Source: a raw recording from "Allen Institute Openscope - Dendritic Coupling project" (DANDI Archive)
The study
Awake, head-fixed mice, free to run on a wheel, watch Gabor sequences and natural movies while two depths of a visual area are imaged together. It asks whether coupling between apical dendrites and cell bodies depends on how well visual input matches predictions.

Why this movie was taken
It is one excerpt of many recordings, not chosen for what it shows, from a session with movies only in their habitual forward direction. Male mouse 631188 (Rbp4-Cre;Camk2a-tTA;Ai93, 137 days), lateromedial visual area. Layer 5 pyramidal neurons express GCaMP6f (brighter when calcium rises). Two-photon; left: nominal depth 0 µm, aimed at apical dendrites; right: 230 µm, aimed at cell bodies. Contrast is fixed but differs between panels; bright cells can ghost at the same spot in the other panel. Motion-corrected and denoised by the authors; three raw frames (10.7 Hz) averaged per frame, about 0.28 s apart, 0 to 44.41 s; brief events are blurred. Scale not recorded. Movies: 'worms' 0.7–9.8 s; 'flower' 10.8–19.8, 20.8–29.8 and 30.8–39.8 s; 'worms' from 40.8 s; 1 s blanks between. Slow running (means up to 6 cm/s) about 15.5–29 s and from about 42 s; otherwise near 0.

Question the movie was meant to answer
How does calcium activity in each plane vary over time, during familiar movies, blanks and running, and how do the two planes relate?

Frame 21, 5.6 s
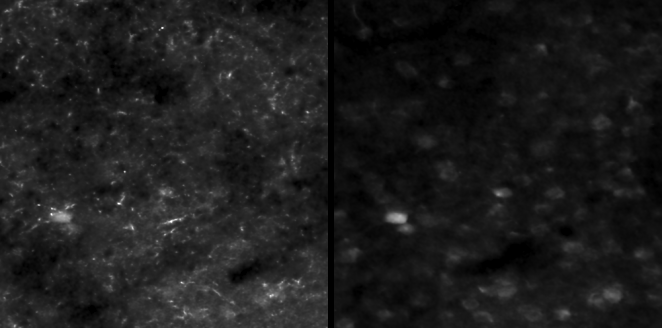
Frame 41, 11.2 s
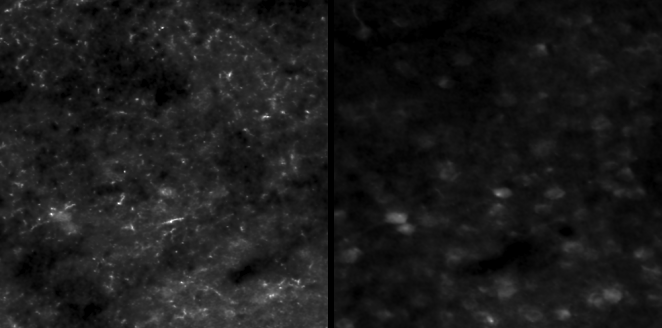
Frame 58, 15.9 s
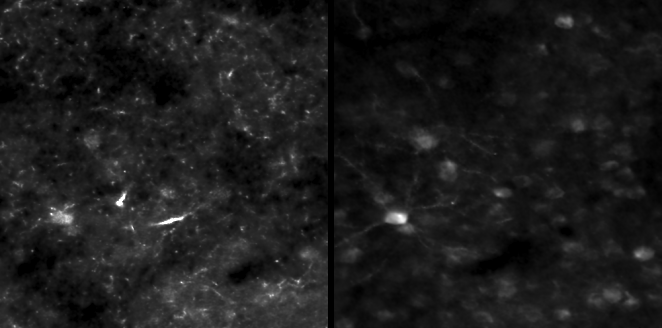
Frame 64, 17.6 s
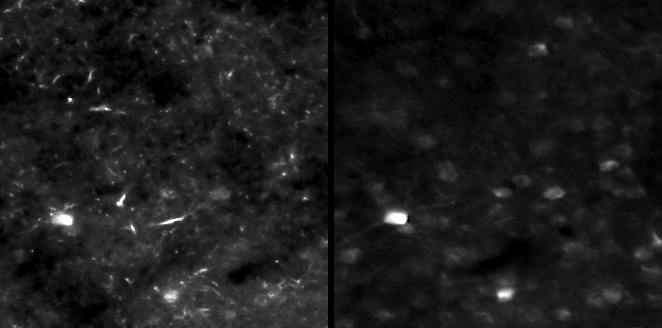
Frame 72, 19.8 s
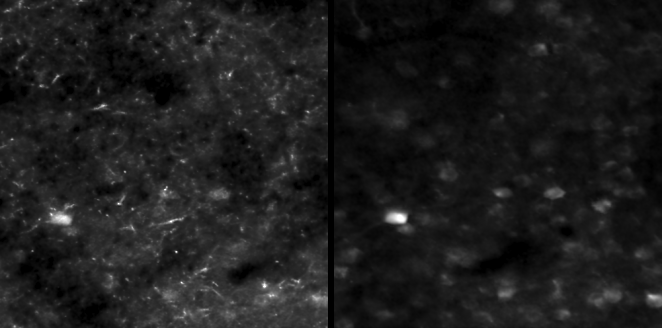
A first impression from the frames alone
Candidate tuft branches join only some of one neuron's bursts, apparently as a step rather than in proportion. Seen: both segments flare close to the display limit with the soma at 15.6 and 29.0 s, but not near 0.8, 20.9 or 41.1 s. The 0.8 s event also saturated the soma and filled its basal-level dendrites, so somatic strength alone does not obviously predict tuft engagement. Established: many layer 5 somatic calcium events fade before the tuft in V1 [PMC6974354]. Inference: a second factor, such as coincident feedback, arousal or dendritic inhibition, may gate the tuft. The two joined events came as running began and as it ended. The segments are untraced and one is visible at rest.

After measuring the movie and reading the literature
Surface branches join some of one neuron's bursts
Two thin branches near the brain surface flared fully with two of one deep neuron's five activity bursts and stayed dark in the other three, although one of the silent bursts reached a similar brightness at the cell body; the branches probably belong to that neuron, but this was not traced, and the two joined bursts were also the largest in total.

Layer 5 pyramidal neurons send an apical tuft to the cortical surface, and whether a burst at the cell body reaches that tuft decides whether the two ends of the cell share a signal. The first reader saw two superficial segments flare with some of one neuron's bursts. That is confirmed: they joined 2 of 5.

The tests that would settle the cause cannot be run here: tracing the branches, full-session traces, pupil size. One test went against the reader's claim that somatic strength does not predict tuft engagement. Deconvolved burst totals place the two joined bursts first and second in 12 of 12 settings. The silent first burst is cut by the start of the clip; credited with its starting level it comes close to them, so the ordering is not secure either way.

What is seen: segments A and B rise by 237 and 178 raw units in the second burst and 227 and 174 in the fourth, while A rises by at most 11 in the other three (noise 1-2). The soma centre clips, so I used edge pixels that never clip. At an edge level of 2100-2300, A reads 610 in the first burst but 821 and 774 in the joined ones. Basal dendrites were brighter in the first burst than in the joined second, and two silent bursts rose faster than it. The segments stay visible at rest and the picture does not shift, so focus, ghosting and display are unlikely causes. Three-frame averaging hides spike frequency but could not hide such flares.

Ownership is likely, about 70%. After correction for choosing among 120 deep regions, 1.4% of time shifts give a correlation as high as this soma's; the best region is this neuron's dendrite. Onset matching alone is weaker: a second cell also matches, and 8% of shifts give some match. That cell's other events and poor correlation speak against it. An unseen neuron remains possible.

A step is compatible with the data, but two joined events cannot prove one. The running link is weak: a silent burst also fell during running. Silent bursts lay near movie onsets, an equally post hoc pattern. The neuron is absent from the same mouse's other fields, and the search in five other movies was confounded by synchrony.

No paper for this dataset was found. The nearest opened paper, PMC6974354, reports that about 40% of V1 layer 5 somatic events fade before the tuft, mostly small ones, with sibling branches acting together. This is one probable example of that kind in LM. What is left as new is a single bright burst that did not appear in the tuft; feedback, arousal or inhibition as its cause is untested.

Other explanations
1. Size- or frequency-dependent loss of back-propagating spikes before the tuft, the known explanation (PMC6974354). For: joined bursts have the largest totals in 12 of 12 settings; spike timing within 0.28 s is invisible. Against: E1 matched them in soma level and exceeded E2 in basal-dendrite filling, and E1 and E3 rose faster than E2. About 45%.

2. A second input gates the tuft. For: the E1 mismatch and engagement early in the burst. Against: the totals above; n = 5. About 22%.

3. The segments belong to another neuron, outside the planes, firing together with this one. For: dense labelling, shared drive, no tracing, 8% onset-only chance. Against: 1.4% shift test and no better imaged owner. About 30%.

4. Display, ghost or focus artefact. Against: outside the soma ghost, silent while the ghost saturates, visible at rest, shifts at most 0.2 px. Under 3%.

Running as the second input: E2 came at running onset and E5 near its end, but E3 also came during running and was silent. Silent E3 and E6 began within about a frame of movie onset and E1 near one, while both joined bursts fell mid-movie. Both patterns are post hoc with n = 5.

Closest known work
Nearest, opened (passages): PMC6974354 (Francioni 2019), single L5 neurons in V1. Same: sibling tuft branches fire together (r about 0.92), about 40% of somatic events fade before the tuft, almost no tuft event lacks a somatic one. Differs: loss is mainly of small events and coupling is unchanged by locomotion; neurons were reconstructed. Left as new here: one example in LM in which 1 of 3 unjoined bursts (E1) was about as bright at the soma as the joined ones, on untraced branches.

PMC13050696 (opened in part): review of variable, sometimes failing back-propagation into tufts; same idea, a review.

PMC10860604 (opened in part): same consortium, populations rather than single-cell coupling; cites Beaulieu-Laroche 2019 (not opened).

PMC13537764 (opened in part): tuft and somatic activity compared across populations in frontal L5.

PMC4358988 (abstract only): coincidence detection through bursts in V1 L5, slice and model.

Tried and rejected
Saturated soma mean as amplitude (clipped; replaced by never-clipped edge pixels and basal dendrites). Cells (92,142) and (118,258) as owners: each joined one event only. Cell (223,293): onsets match both events, but it has extra events and r = 0.15. My first shift test, 0 of 153 for this soma, ignored the choice among ROIs; it is replaced by the corrected 1.4% and 8% figures. The branch at (65,206) follows the lower neuron's one burst: it shows that a superficial flare is detectable, but gives one event. Automated search in five other movies: confounded by synchrony. The script in a check failed after its first dendrite, so only that profile is used. B's rise after E3 is not counted as joining.

